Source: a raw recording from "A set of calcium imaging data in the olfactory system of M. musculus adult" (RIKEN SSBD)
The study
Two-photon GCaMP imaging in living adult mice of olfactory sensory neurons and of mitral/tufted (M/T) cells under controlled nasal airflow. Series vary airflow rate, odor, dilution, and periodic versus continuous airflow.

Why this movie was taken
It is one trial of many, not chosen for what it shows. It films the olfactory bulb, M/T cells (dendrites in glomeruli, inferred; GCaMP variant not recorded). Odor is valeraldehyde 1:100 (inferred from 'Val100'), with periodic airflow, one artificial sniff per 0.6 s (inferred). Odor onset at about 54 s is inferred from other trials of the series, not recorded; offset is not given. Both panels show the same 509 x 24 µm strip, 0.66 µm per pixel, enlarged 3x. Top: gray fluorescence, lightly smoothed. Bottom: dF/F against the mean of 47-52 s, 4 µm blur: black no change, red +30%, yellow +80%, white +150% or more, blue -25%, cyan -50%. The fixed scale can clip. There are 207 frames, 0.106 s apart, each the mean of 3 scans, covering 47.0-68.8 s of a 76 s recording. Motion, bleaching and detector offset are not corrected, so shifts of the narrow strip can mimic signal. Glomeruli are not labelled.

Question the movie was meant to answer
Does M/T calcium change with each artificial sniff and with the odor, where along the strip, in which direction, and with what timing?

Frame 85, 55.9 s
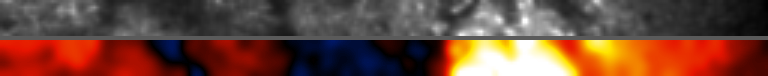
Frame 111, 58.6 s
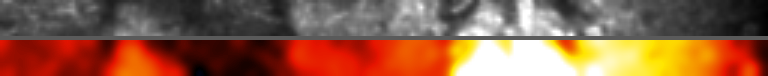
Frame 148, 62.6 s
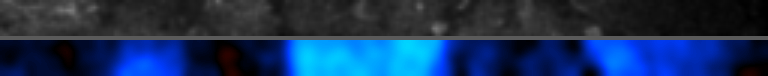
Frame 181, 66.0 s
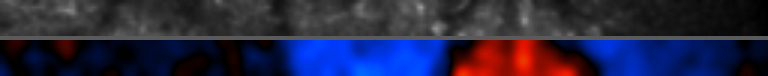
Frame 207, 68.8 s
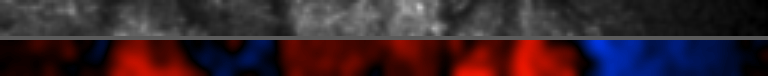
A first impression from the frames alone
The strongest odor responder empties, then gains a growing airflow-locked rhythm that stays several times larger than before odor. Frames: the kymograph shows faint pre-odor bands (about 5%), a saturating odor response, return to the mean by about 61.4 s, about 2 s with almost no rhythm, then bands that grow from about 64 s to +30-35% by 65.3 s and persist to the end at +26-33%. Troughs return to near the mean, so this is not a slow calcium tail. Inference: simple washout should shrink responses rather than grow them after a silent interval. Candidates are recovery of adapted sensory neurons combined with raised gain, lasting M/T sensitization, release from inhibition, or residual odor returning as receptors recover. The gain is clear here; its cause and its reproducibility are not.

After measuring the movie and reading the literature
After odor, one spot's sniff rhythm grows, delayed
In one mouse trial, the spot of the smell-processing area that answered an odor most strongly went quiet when the odor ended, then over about three seconds built up a rhythm locked to each artificial sniff that was about 2.5 times larger than before and some 60 ms later relative to a neighbouring spot; leftover odor could not be excluded as the cause.

This is one odor offset in one trial. The tests that would settle the cause (blank air, repeats, an odor record at the nose, sensory-axon imaging) could not be run.

Before odor, the glomerular stretch right of the bright central glomerulus (R) follows each artificial sniff weakly, 11% peak-to-peak. Valeraldehyde, from about 54.8 to 60.6 s, drives R beyond the display range. When it ends, R falls to baseline within about 0.8 s and slightly below.

The first reader's main observation holds. The rhythm is small for about two cycles, is back to pre-odor size near 62.9 s, overshoots from 64.1 s and stays on a plateau from 65.3 s without significant decay. The plateau is 2.4-2.5 times the earlier rhythm, also in undivided fluorescence; 5 of 5 late cycles exceed all 11 pre-odor cycles. 'Several times' and '2 s of near silence' are overstated. Troughs return near baseline, so this is not a slow calcium tail.

The rhythm is also delayed. R lags the central glomerulus by 79±8 ms before odor, 4-13 ms during it and 141±2 ms afterwards, again 5 of 5 against 11. The delay is present in the first cycle after odor, before the growth. The late rhythm is therefore neither the old one scaled up nor the strong odor response returning. Two of the other regions (L0, L1) keep their timing within 14 ms; L2 is too weak to judge and D changed. Three regions grow and three shrink, which argues against airflow change or global gain.

Results against this reading: unaligned single-cycle lags overlapped before windows were aligned; R's fine structure changed more than that of L0, L1 and C (0.92 late, 0.992 split-half), so a small focus shift is not fully excluded; and the gained amplitude follows the odor map (r=0.89). Three-scan averaging is the same throughout and cannot create the change.

The cause stays open. A post-odor change in the driven glomerulus, in sensory neurons or bulb circuit, and weak leftover odor unmasked by recovery from adaptation are about equally likely (42% each). Leftover odor explains the selectivity and the delay; fast clearance, late growth and a flat plateau count against it.

The probable source, Iwata and colleagues 2017, was not open, so I cannot say whether they plot this. The nearest paper opened, PMC13066794, reports persistent post-odor activity in M/T glomeruli, as an inverted afterimage. Growth and delay of the airflow rhythm in the most excited glomerulus was not found in ten searches or the passages read. It is a well-measured single case of a known class.

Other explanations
1. Weak leftover odor becoming visible as adapted receptors or inhibited M/T cells recover: about 42%, as likely as the preferred reading. For: selects the strongest responder, follows the odor map, weak odor usually answers later (established knowledge); PMC6597857 attributes small transients just after odor to incomplete clearance. Against: fast fall at offset, delayed growth, flat plateau. Not excluded.
2. Focus or lateral drift bringing other dendrites of R into the plane: about 8%. For: R structure correlation 0.92, lower than L0, L1, C, and only partly explained by the 0.44 px shift. Against: a changed activity pattern gives the same drop; growth is in all 12 sub-blocks; delay is there from the first cycle.
3. Slow calcium tail or indicator kinetics: under 4%; troughs return near baseline after the mean had dropped below it.
4. Airflow change: about 2%; period unchanged, C and L0 slightly smaller.
5. Processing: under 2%. The 3-scan mean samples 5.7 frames per cycle and is the same before and after; undivided fluorescence shows the growth; late frames do not clip; neighbours' signals predict 0.033 of the 0.067 rhythm, so scatter is not enough.

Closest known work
Nearest opened: PMC13066794: two-photon imaging of M/T dendrites in glomeruli of awake Thy1-GCaMP6f mice; after odor, activity is anticorrelated with the odor response and odor-specific through the intertrial interval. Same: persistent glomerulus-specific post-odor activity. Differs: an inverted afterimage, whereas here the strongest responder is raised; the passages read give no sniff-locked size or timing after odor. Left as new: growth and delay of an airflow-locked rhythm in the driven glomerulus, in one trial.
Patterson, Lagier and Carleton 2013, odor afterimage (PMC3761593, tried, not open): known only from citations in checks.
PMC6597857 (opened): artificial inhalation; small transients just after odor, attributed to incomplete clearance. No delayed growth in the passages read.
PMC4585128 (opened): 30 s odor depresses later odor responses for minutes through peripheral adaptation; opposite sign, tests odor rather than air.
PMC3578271 (opened): transient OFF responses in juxtaglomerular neurons.
PMC7378796 (opened): baseline sniff-locking; no after-odor test in the passages read.
PMC4672005 (opened): odor adaptation and concentration change M/T response latency and amplitude; not after odor in the passages read.
PMC13116878 (opened): airflow-driven basal map; no brief post-odor test in the passages read.
PMC5719977 (opened): the search words found only a methods passage.

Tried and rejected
Global gain change: rejected, L2 falls to 0.30x and C to 0.82x. Return of the strong odor response: rejected, R's late timing is later than both pre-odor and odor timing. 'All neighbours keep their timing': dropped; only L0 and L1 do so (within 14 ms), L2 is too weak to time, D changes. Absolute phase from an assumed period: period-dependent (R shift 26-93 ms), replaced by lag to C. Unaligned single-cycle lags: overlapped and biased the control regions too, replaced by aligned, detrended cycles. '2 s with almost no rhythm': not upheld. Scatter from neighbours: predicts about half of the late rhythm at most. D: dim and possibly mixed with R, not interpreted. Dim-gap ROIs added nothing.

